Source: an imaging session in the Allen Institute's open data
# A run moves the eye and changes the gain: middle-depth visual cortex in a restless mouse

This mouse covered about 530 metres in an hour with its head held still. It ran in 106 bouts, and its eye marked their edges. The eye often flicked backward just before a run, jumped forward as the wheel began to turn, and jumped back when the wheel stopped.

For the excitatory neurons of its primary visual cortex, a run was therefore several events at once. The picture slid across their receptive fields. Some cells signalled which way the eye had jumped. Visual responses grew, often doubling, while spontaneous activity fell. The first of these events mattered more than one might expect in a head-fixed animal: a gaze difference of about 10° removed two thirds of the resemblance between two responses to the same film, whereas the passage of half an hour removed almost none.

## The circuit and the experiment

Primary visual cortex (V1) receives signals from the eye by way of the thalamus. They arrive mainly in layer 4 and the lower part of layer 3, and pass upward into layers 2 and 3. Each neuron answers to a small part of the visual field, its receptive field. The same neurons also receive input related to arousal and movement.

The cells described here lay 242 to 322 micrometres below the surface, probably in deep layer 2/3 and near the top of layer 4. They belonged to a 102-day-old male whose excitatory neurons made the calcium indicator GCaMP6s. The Allen Institute's V1 Deep Dive project imaged six planes, 16 micrometres apart, six times a second. Many cells showed up in more than one plane, and 2,680 outlines came down to about 1,836 distinct cells. "Activity" below means firing inferred from their calcium signals. It follows the stimuli closely but can appear up to about 0.3 seconds early.

The mouse had no task and no reward. It saw drifting striped patterns (gratings), either filling the screen or confined to a 30° patch, along with flashed spots, photographs, 30 repeats of a 30-second film, and five minutes of plain grey. The cells behaved like ordinary V1 neurons. Of the whole population, 31% distinguished among the full-screen gratings, 25% among the small ones, 30% had a receptive field that spots could map, and 91% followed the film repeatably. Chance would give 1% in each case.

## 1. The eye jumps when the legs start and stop

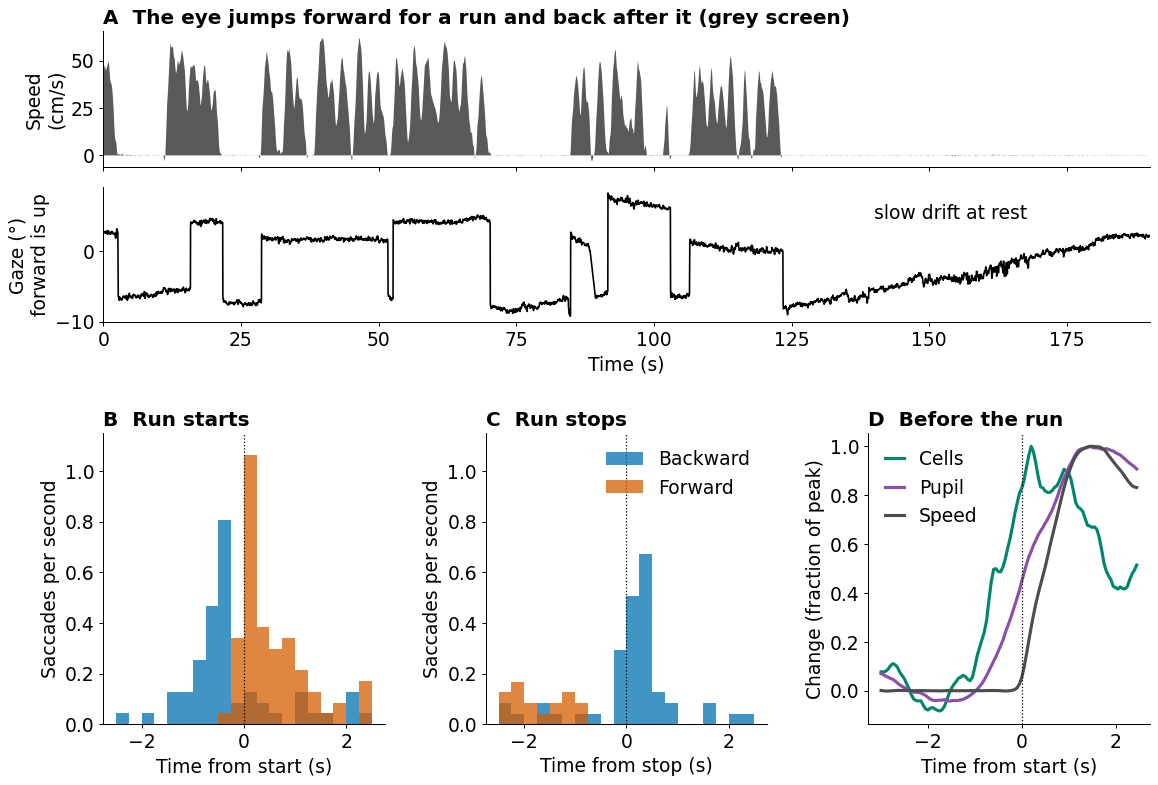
The mouse ran for 47% of the session, at a median of 34 centimetres per second. A typical bout lasted 12 seconds and consisted of surges about 3 seconds apart (panel A).

The eye made 505 saccades, the quick jumps that redirect gaze. Forward saccades, toward the nose, were typically 9° in size and backward ones 7°. These angles are estimated from how far the receptive fields moved, and the direction is inferred from the layout of the screen. Saccades came 14 times a minute during and around movement. In the remaining 21 minutes of stillness there were only eight.

They also came in a set order (panels B and C). Of 94 starts from rest, 40% were preceded by a backward saccade, typically half a second before the wheel moved. Half were followed by a forward saccade, typically a quarter of a second after it. Of 95 stops, 39% came with a backward saccade and none with a forward one. Chance coincidence would give 6–8% for each. On average, starting to run carried gaze 3° forward.

The resting eye did not stay put either. In all nine rests longer than 40 seconds it crept forward, by 2° to 12°.

Other work shows that saccades in head-fixed mice accompany attempted head movements, and that the superior colliculus, a midbrain orienting centre, can drive both (Zahler and colleagues, eLife, 2021). A reasonable guess is that this mouse began and ended its runs with a habitual shift of posture, and that the eye took part in it. Head forces were not measured, and another mouse might have another habit.

## 2. The cells stir before a run but predict it poorly

When something was on the screen, population activity began to climb about 0.85 seconds before the wheel moved (panel D above). The pupil reached the same fraction of its rise about 0.4 seconds before the wheel. Across 85 starts, activity between 0.8 and 0.3 seconds before movement stood 58% above its earlier level. It peaked at more than double that level just after the start. The lead over the wheel is larger than the timing error of the method, but the lead over the sluggish pupil means little.

This might look like a plan to run. But a similar rise, of 49%, accompanied 127 pupil dilations that led to no run at all, and nine starts on grey showed only 14%. Nor did the rise need an eye movement: in 39 starts with no saccade beforehand, it was still 40–50%. Much of the early signal was shared with the neuropil, the mesh of axons and dendrites around the cells. With the neuropil fully subtracted, average cell brightness showed no early rise, although large calcium transients still became more frequent.

The pupil was the better forecaster. Half a second before a start, pupil size ranked that moment above an ordinary resting moment 85% of the time. Cortical activity did so only 62–63% of the time, where guessing gives 50%. The pupil benefited because the mouse often restarted while it was still wide from the last run; equally far into a rest, the scores were 71% and 59%. The early rise is most simply explained as V1 receiving a surge of arousal.

## 3. Gaze decides which cells answer

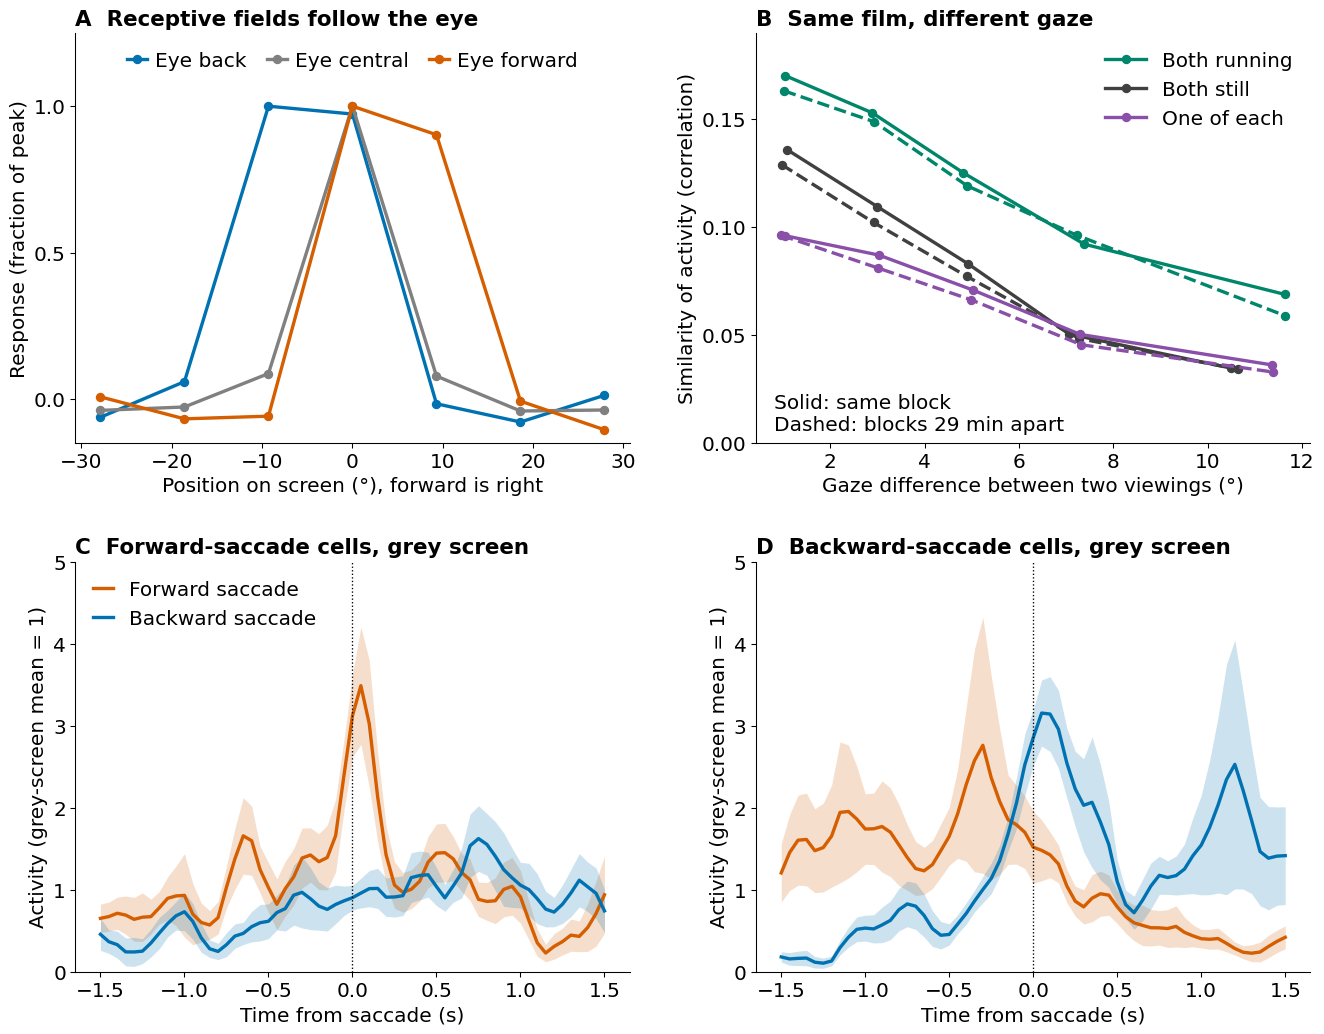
Receptive fields moved with the eye (panel A). Between the most backward and most forward quarters of eye positions, they shifted across the screen by about 10°. Allowing for gaze raised the share of response variation that the spots could predict, on held-out trials, from about 3% to 5.3%. A mismatched gaze record gave only 1.9%. The shift per unit of eye movement was nearly the same at rest and during running.

The consequence was clearest during the film (panel B). When two viewings of the same half-second had gaze within 2° of each other, their patterns of activity across cells correlated at 0.13. That figure is low because single responses are sparse and noisy. With gaze about 7° apart it fell to 0.06, and beyond 9° to 0.04. The decline held when both viewings were made running, when both were made at rest, and after allowing for pupil size. Moments near saccades were left out.

Time did far less. At matched gaze, viewings within one block correlated at 0.132, and viewings in blocks 29 minutes apart at 0.128. Behavioural state had an intermediate effect: the correlation was 0.17 for two running viewings, 0.13 for two resting ones, and 0.10 for one of each.

The small grating showed the same geometry. It sat slightly forward of most of the receptive fields. Among the third of cells mapped nearest to it, about 30% were tuned to it, against about 10% of the farthest third. Full-screen gratings engaged both groups about equally. A 10° forward shift of gaze, which carried the far cells' fields toward the patch, raised their activity by about 48%, after allowing for running.

No special mechanism is needed here, since V1 is a map of the retina. The finding lies in the size of the effect. An appreciable part of what looks like unreliability in these neurons is a faithful response to an image that has moved.

## 4. Some cells report saccade direction even on a blank screen

By a strict test, 86 cells (5%) responded differently to the two directions of saccade, 41 favouring forward and 45 backward. The count depends on the measure; slow changes in cell brightness gave 25%.

A saccade sweeps the image over the retina, so such responses could be purely visual. The grey screen offers a test. Two groups, of 23 and 35 cells, were chosen using only saccades made during patterned stimuli. On grey, each group was still about twice as active after its preferred saccade as after the opposite one (panels C and D above). The two tall side peaks in panel D both come from one large burst between two saccades.

A readout of the whole population, trained without any grey-screen data, named the direction of 24 of the 29 grey-screen saccades. Using cell brightness with the neuropil subtracted, it named all 29, and the neuropil alone did almost as well. A cell's preferred saccade was unrelated to its preferred direction of horizontal grating motion (correlation −0.04).

Forward saccades tended to accompany speeding up, and on grey always did, so the cells might have been reporting acceleration. That is part of the answer: on grey, speed changes without a saccade moved the readout about 40% as far as saccades did. Yet across the session, among saccades matched for change in speed, the population still ranked a forward and a backward one correctly 86% of the time, compared with 95% overall. Movement of the brain in depth is an unlikely source. The brightness changes it would produce accounted for under 1% of the differences among cells.

Miura and Scanziani (Nature, 2022) found that V1 receives a non-visual, direction-specific saccade signal from the pulvinar, a higher-order thalamic nucleus. Its preferred direction is independent of a cell's visual preference. The cells here fit that account. This session cannot identify the source, however, and it cannot exclude the edges of the screen or an attempted head movement as the trigger.

## 5. Running quiets the idle circuit and amplifies the driven one

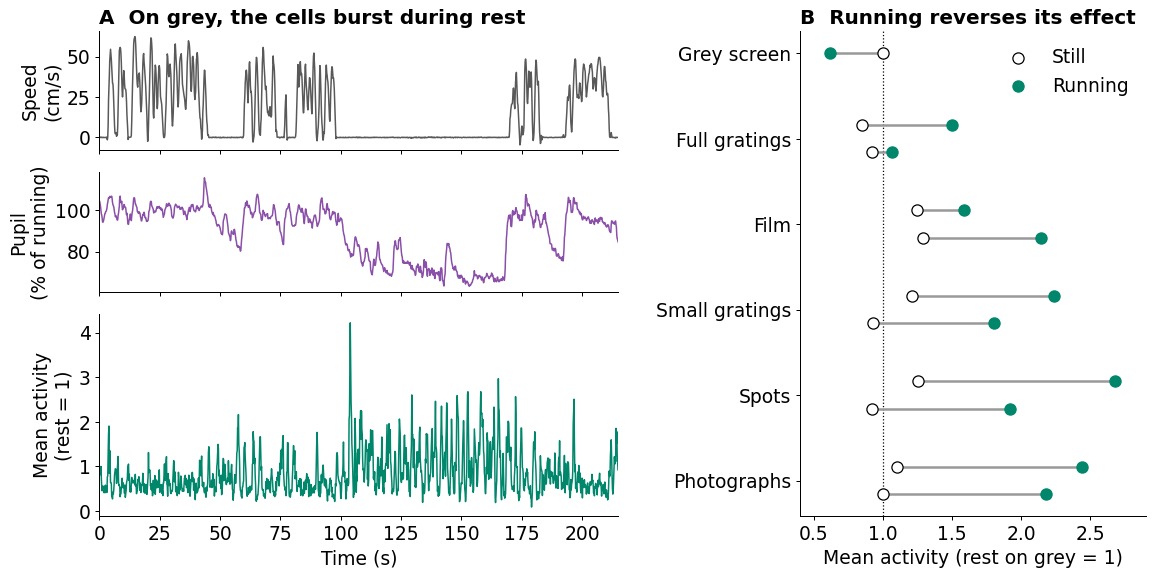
On the grey screen, running lowered mean activity by 38%. It significantly suppressed 22% of cells and excited only 1%, no more than chance. The suppression appeared at all six depths.

What running removed was a resting pattern of shared bursts (panel A). Population bursts came about 1.4 times a minute during running, 10 times a minute at rest, and 15 times a minute when the pupil was smallest. Even with the mouse still, activity was about 40% higher with a small pupil than with a wide one. Against the 24 seconds of rest with a running-sized pupil, running lowered activity by only 10%. The quieting therefore seems to follow arousal more than leg movement.

With a pattern on the screen, the effect reversed in all ten stimulus blocks (panel B, one line per block). Running multiplied activity by 2.1–2.2 for spots and photographs, about 1.9 for small gratings, 1.3–1.7 for the film and 1.2–1.8 for full-screen gratings. During the spots, 60% of cells were significantly more active when the mouse ran, and almost none were less active. The boost favoured what a cell already preferred. Tuned cells responded 2.8 times as strongly to their best full-screen grating, but only 1.4 times as strongly to the perpendicular one.

The two effects together changed how much vision stood out. At rest, the population was only 1.1 times as active with stimuli as with grey, although the stimuli still determined which cells fired. During running it was 2.9 times as active.

Neuropil did not create the reversal. Counting only large transients that remained after its subtraction made both effects stronger. Nor was the boost a by-product of gaze. Comparing identical moments of the film gave a factor of 1.30, and matching gaze as well left 1.27.

Larger visual responses during locomotion are well established. Pakan and colleagues (eLife, 2016) showed that the effect depends on context: in darkness, excitatory cells largely ignored running, while several classes of inhibitory cell stayed responsive to it. Here, on a lit grey screen, the excitatory cells were actually suppressed. A plausible mechanism is that arousal ends the slow, shared fluctuations of the resting cortex and recruits inhibition, while strengthening the response to input from the eye. Inhibitory cells were not recorded, and the suppression rests on a single five-minute period.

## 6. The first response to gratings fades and barely recovers

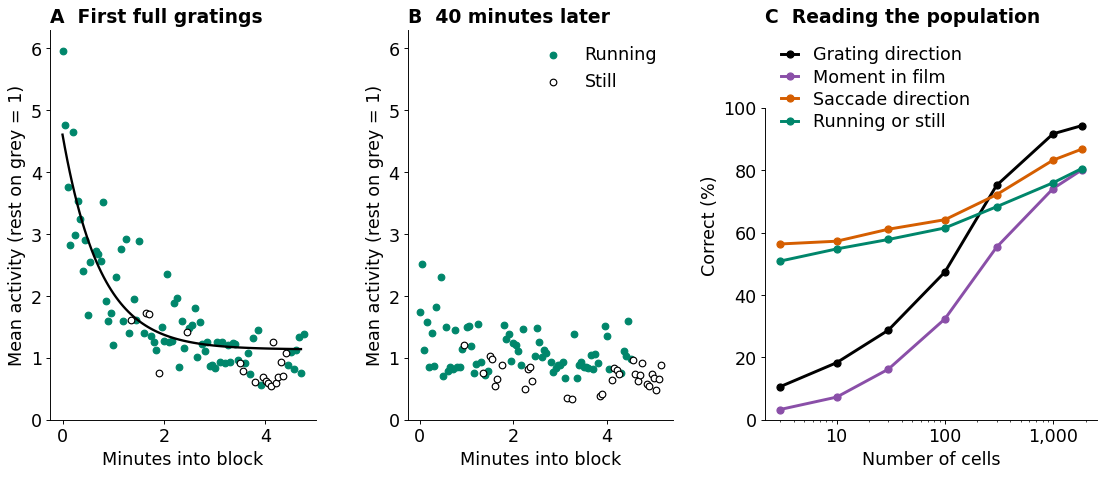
The session opened with full-screen gratings, and the cells answered vigorously. That response then collapsed, with a time constant of about 45 seconds (panel A). After three minutes, activity on running trials was 71% below that of the first ten trials. The decline was widespread, with 94% of cells less active late in the block than early.

The mouse had not become drowsy. Its speed on the trials compared was 27 and 26 centimetres per second, and its pupil diameter differed by about 1%. Large transients free of neuropil fell by 62%, declining in three quarters of the cells that had them. Bleaching of the indicator is a poor explanation, because spots and photographs later drove the same population strongly.

The cells mostly scaled down and kept their preferences. Responses to the preferred direction fell by 70% between the first and last thirds of the block, and responses to the perpendicular directions by 67%. Part of the decline may have been specific to what had been seen. Beyond the effect of elapsed time, each doubling of exposures to an orientation reduced the response to it by about a fifth, though less clearly with neuropil subtracted.

Forty minutes later the full-screen gratings returned. Their first ten trials evoked only 40% of the original activity (panel B). Five minutes of small gratings had just ended and the pupil was 11% narrower, so fresh adaptation and lower arousal may both have limited the recovery.

Layer 4 cell bodies are known to respond less to familiar gratings and to adapt strongly to them within a session (Kim and colleagues, Frontiers in Cellular Neuroscience, 2020). Weakened excitatory synapses or growing inhibition could each produce this pattern. But these gratings were also the first stimulus of the session, so habituation to gratings cannot be fully separated from the waning of a general response to the start of stimulation.

By the second set of blocks, the full-screen grating drove less activity than the small patch: 53% as much during running and 71% as much at rest. That fits surround suppression, in which stimulation outside a receptive field weakens the response, although before it faded the full-screen grating was the stronger stimulus. Running is reported to relieve this suppression (Ayaz and colleagues, Current Biology, 2013), and here it did not appear to. The comparison is imperfect, because running also moved the receptive fields toward the patch.

## 7. Reading the circuit takes hundreds of cells

A few dozen randomly chosen neurons said little about any single moment (panel C above). On held-out trials, 30 cells identified which of twelve directions a grating moved in 29% of cases, against 8% by chance. With 100 cells the figure was 47%, with 300 it was 75%, and with all of them 94%. Naming the correct half-second of the film, out of sixty, succeeded 32% of the time with 100 cells and 80% with all.

Behaviour was spread at least as thinly, even though each question had only two answers. Saccade direction was read correctly 64% of the time from 100 cells and 87% from all. Running was told from rest, across all screen conditions, 62% of the time with 100 cells and about 80% with all. These figures are lower bounds, set partly by slow imaging and a simple readout; large neuropil-free transients revealed running about 90% of the time.

Part of the signature of running held whatever was on the screen. A readout trained only during stimuli ranked a running moment on grey above a resting one 76% of the time. But the overall effect changed sign, lowering activity on grey and raising it when there was something to see. In this mouse, running showed most plainly in how strongly the cells answered the image, and in which part of the image the eye delivered to them.

